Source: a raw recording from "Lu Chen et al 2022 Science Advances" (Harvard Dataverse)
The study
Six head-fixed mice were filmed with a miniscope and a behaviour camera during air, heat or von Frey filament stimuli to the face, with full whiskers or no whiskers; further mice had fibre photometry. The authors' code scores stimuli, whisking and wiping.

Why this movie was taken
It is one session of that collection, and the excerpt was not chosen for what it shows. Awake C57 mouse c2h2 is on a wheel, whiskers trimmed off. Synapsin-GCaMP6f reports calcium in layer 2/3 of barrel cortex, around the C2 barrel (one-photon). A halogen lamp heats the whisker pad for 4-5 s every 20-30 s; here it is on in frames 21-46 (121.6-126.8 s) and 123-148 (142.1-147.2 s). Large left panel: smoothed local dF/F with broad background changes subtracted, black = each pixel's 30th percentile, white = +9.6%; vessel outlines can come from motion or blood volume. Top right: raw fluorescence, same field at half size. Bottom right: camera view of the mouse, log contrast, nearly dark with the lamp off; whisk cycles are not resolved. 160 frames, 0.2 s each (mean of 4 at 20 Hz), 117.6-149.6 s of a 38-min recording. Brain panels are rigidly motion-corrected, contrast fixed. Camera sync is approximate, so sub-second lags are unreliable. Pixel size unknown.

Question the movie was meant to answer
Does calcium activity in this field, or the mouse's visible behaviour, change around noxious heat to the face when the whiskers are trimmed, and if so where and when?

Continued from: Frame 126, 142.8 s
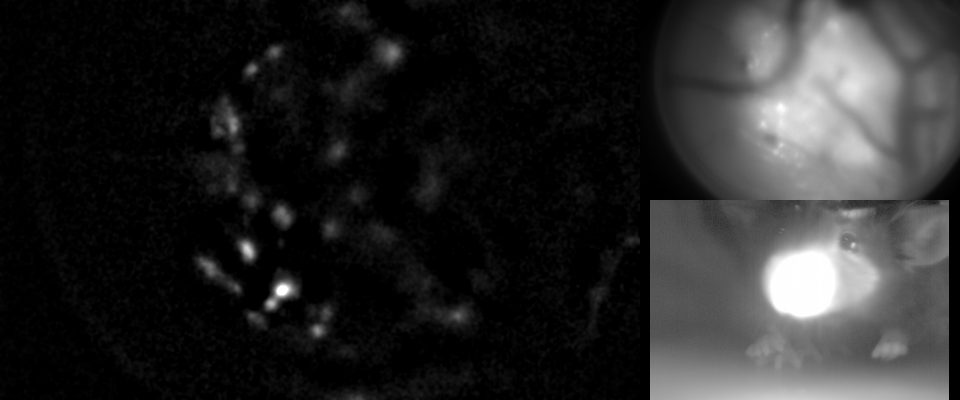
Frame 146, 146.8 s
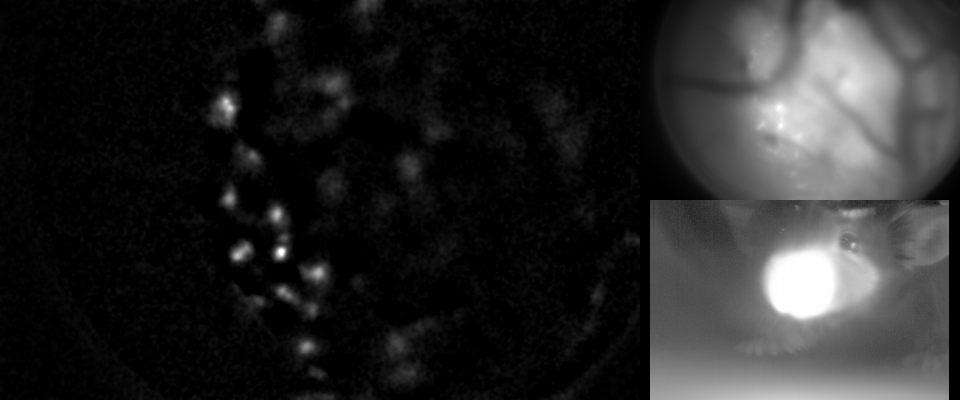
Through four and a half seconds of the second heating, layer 2/3 again hands activity between small groups, but the total active area does not build as it did the first time. The brightest edge-side site fades gradually after 144.2 s. The strip site that was intense late in the first heating climbs from 143.6 s and stays at or near the top of the display range until about 146.2 s, then declines while the lamp is still on. A compact site toward the field's edge, also active through the first heating, rises from 143.4 s. By 146.2 s two sites deeper in the field start taking over, and a compact site strengthens in the pocket by the large vessel. Matching bright points in the raw fluorescence support real calcium entry. The mid-field site recruited at 142.8 s is lost by 144.8 s, so it was a transient.

The mid-field patch that tracked the first heating returns in the same place from 143.4 s, about 1.3 s after lamp onset, and holds a plateau at 144.4-146.8 s, half as strong as before. This repeat is the best candidate here for a heat response, although vessel outlines flare around 143.4 s. The strip site fired with the lamp off too. Forepaws keep exchanging positions, consistent with running; no wiping is visible.

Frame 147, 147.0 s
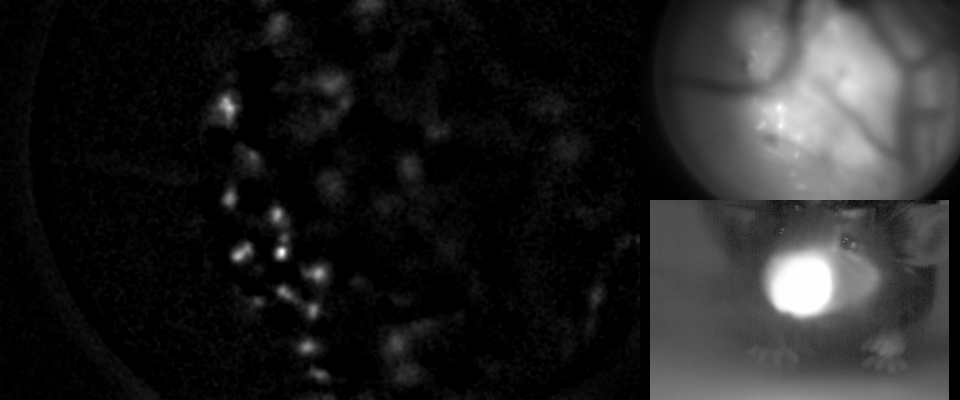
The mouse keeps stepping as the second lamp pulse begins to fade, and layer 2/3 again shows no shared local response to the dimming. The forward digits beneath the snout are now fainter, splayed and set lower. Farther back, a rounded paw with spread digits below it now stands below the ear, where only low, faint digits showed before. Dimming alone would not bring a paw into view, so this fits another stride. Neither paw is wiping, but glare still covers the snout.

In cortex, the two deeper sites that began taking over by 146.2 s and the compact site by the large vessel hold their places and nearly their brightness, so their firing probably continues. Two small sites at the strip's edge-side end brighten slightly. The window rim brightens in the same frame, so slight brain motion could contribute, and they must persist to count. Snout skin probably remains warm, so any nociceptor drive should outlast this change, as I argued after the first pulse.

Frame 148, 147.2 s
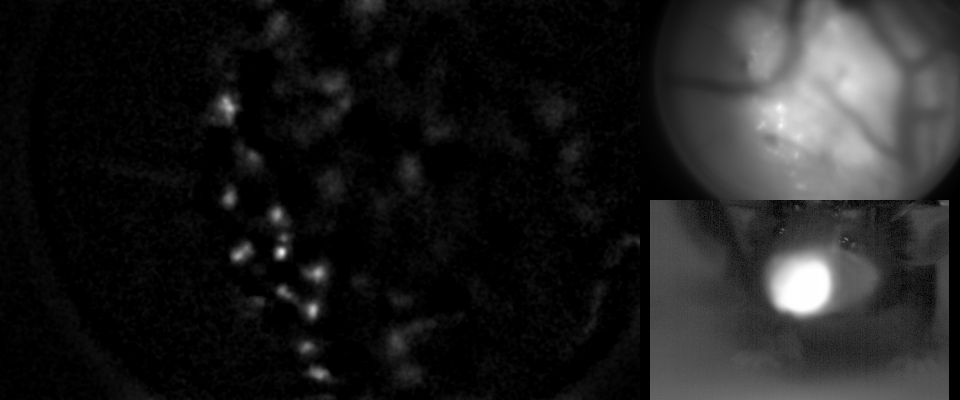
The lamp is fading from the heated pad while the mouse keeps stepping, and layer 2/3 largely holds the local pattern it had built by late heating. The rounded paw below the ear and the splayed digits beneath the snout have both left their places. Only a faint blurred limb and low digits remain, and the dark flank now shows beside the head. Dimming hides detail, but these displacements fit another stride. No wiping is visible, though the snout still saturates the camera.

In cortex, the deeper pair and the site by the large vessel stay calcium-elevated. Of the two small edge-side sites I asked to persist, the outermost brightens further while its neighbour dims slightly. The rim is fainter now, so a local rise in firing is somewhat likelier than motion for the outermost one, though two frames remain thin evidence. The compact sites share no off-response, but raw fluorescence has dropped across the field by about 2.6% in the last two frames, a change the background-subtracted view hides. It includes the large vessel and the dim margin, so blood volume or focus is likelier than neurons falling silent together.

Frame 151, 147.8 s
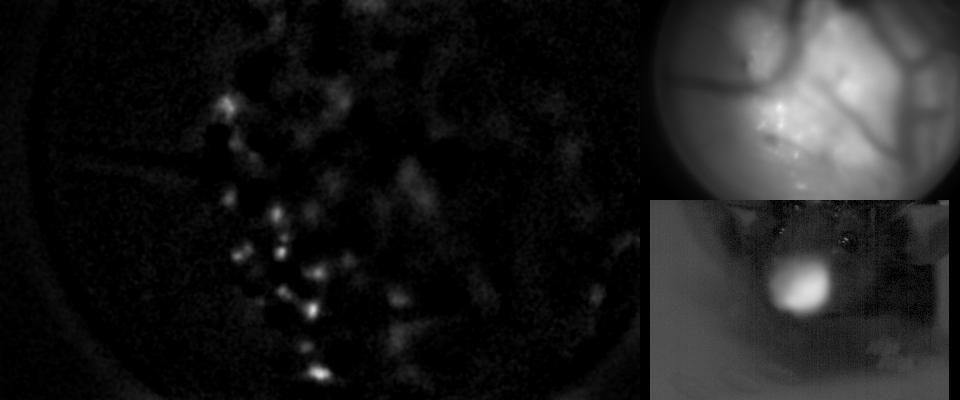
Heating has ended, yet the mouse keeps running, and layer 2/3 sites adjust locally rather than together. Digits stand low below the ear at 147.4 s, beneath the snout at 147.6 s and below the ear again at 147.8 s, as expected from alternating strides, and wheel markings sweep past at 147.8 s. The lamp's afterglow no longer saturates the camera by 147.8 s, and no paw covers the visible snout, so there is no sign of wiping.

The outermost edge-side site passes the persistence test I set: it keeps brightening for three more frames and reaches the top of the display range, while its neighbour dims. These opposite changes make a local bout of firing much likelier than brain motion. The outer-flank site weakens and one of the deeper pair dims slightly, but the site by the large vessel holds. The edge-side rise began before lamp-off, as one did in the first trial, though at a different site. Running or ordinary turnover explains it as well as warm skin does.

The mid-field patch changes shape but its core is falling, as it did after the first pulse. Raw fluorescence across the whole field is now about 4% below its value at 146.8 s, over vessels as well as tissue, so blood volume or focus probably contributes to this fall.

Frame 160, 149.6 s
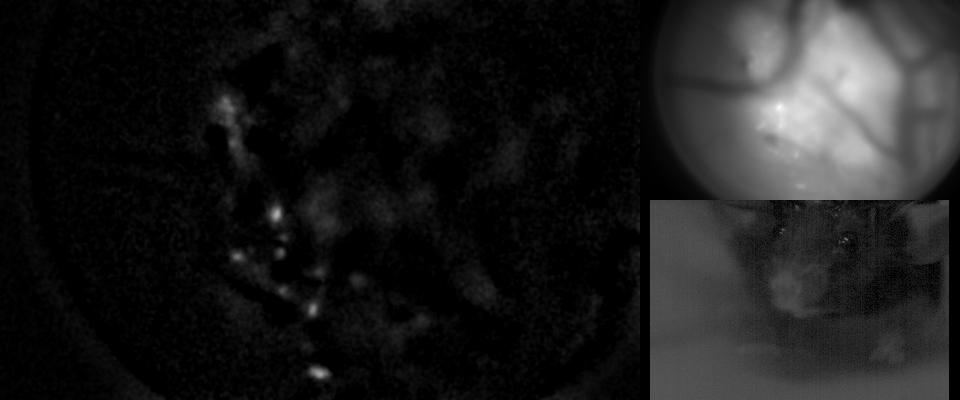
Layer 2/3 winds down unevenly in the two seconds after heating, as separate local bouts taper. Most of the edge-side cluster dims, and the outermost site falls slowly from the top of the display range, more gradually than GCaMP6f would after an abrupt stop, so its firing is probably waning. One strip site stays strongly elevated, while the outer-flank site nearly vanishes by 149.0 s and partly returns by 149.6 s. The compact site by the large vessel becomes a diffuse streak, which could be neighbouring cells or vessel-related signal. The mid-field patch fades nearly to baseline, repeating its fall after the first pulse. Raw fluorescence bottoms out across the whole field near 148.0 s, about 5% down, and recovers partly; it dips over vessels too and did not dip as far after the first pulse, so it is probably optical or vascular.

The mouse keeps running: digits come and go beneath the snout and below the ear, and the flank widens then narrows. The snout clears as the glow fades, with no wiping.

Across both trials, most compact sites turn over much as they do without the lamp. The mid-field patch and one site toward the field's edge are the exceptions, active through both heatings and weak between them; two trials in a running mouse make them candidates, not proof.

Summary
Somatosensory cortex receives whisker-pad touch and heat signals through brainstem and thalamus, and layer 2/3 of barrel cortex also becomes more active during running and whisking without touch (PMC6565743). In this movie, small groups of neurons, mostly along one side of the field, fire in overlapping bouts lasting up to a few seconds, and the same sites often return. Before the lamp (117.6-121.4 s), the active sites were already changing. During the first heating (121.6-126.8 s), activity built up to the most extensive of the excerpt at 126.5 s, nearly twice the pre-heat area, as strip, edge-side and mid-field signals were recruited. It shrank after the lamp went off, reached its low near 134-135.5 s and rebounded at 136.5-139.9 s without heat. The second heating (142.1-147.2 s) brought staggered local recruitment with no such build-up, then uneven tapering until 149.6 s. Changing paw positions and passing wheel markings show stepping before, during and after heat, and no wiping was visible.

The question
The movie answers this partly. Most compact sites changed as much with the lamp off (128.3-131.9, 136.5-139.9 s), so their late recruitment cannot be called heat-specific. Two signals followed both heatings. A broad mid-field patch rose 1.3-1.6 s after each lamp onset (from 123.2 and 143.4 s), held a plateau until the lamp dimmed and fell over 2-4 s, staying weak or absent otherwise; the second response was half as strong. One compact site toward the field's edge was also strong in both heatings and weak between them. With about 80 sites compared, a few such matches are expected by chance, and blood volume could contribute to the patch. No shared local response appears at onset or offset. Raw fluorescence fell about 5% across the field at the second lamp-off (146.8-148.0 s), vessels included, but not comparably after the first, so it is probably optical or vascular. Background subtraction hides uniform changes and the display floor hides suppression. In three other trimmed mice of this collection, active area rose during five of six heatings, sometimes with vessel changes, so a real effect is plausible. Behaviour shows continued stepping without visible wiping; whisking is unresolved.

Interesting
1. The mid-field patch rose and fell with the lamp twice, with a delay that suits skin warming and excludes stray light. My confidence that it follows heat is moderate, and low that it is nociceptive calcium. In anaesthetised mice, noxious heat drove layer 2/3 in dysgranular cortex but not in the barrel field (PMC9243138), so the patch's place on the barrel map matters. Test it by averaging all trials, with heatless light, a calcium-independent reference channel, skin temperature and running speed.

2. Close neighbours fired in separate, recurring bouts; one site by the large vessel fired around 122, 130, 137 and 140.5 s, only once during heat. I am fairly confident of the turnover, but not of its cellular identity. Two-photon imaging with cell-type labels and shuffled-time statistics would test whether the ordering exceeds chance.

3. This mouse kept stepping without wiping during both heatings. In two other trimmed mice, paws on the snout stand out through the same glare, so repeated wiping would probably have been seen here. The heat may have been mild, the mouse habituated, or running may have suppressed wiping; the cause is a guess. Compare graded temperatures, early and late trials, and resting versus running.

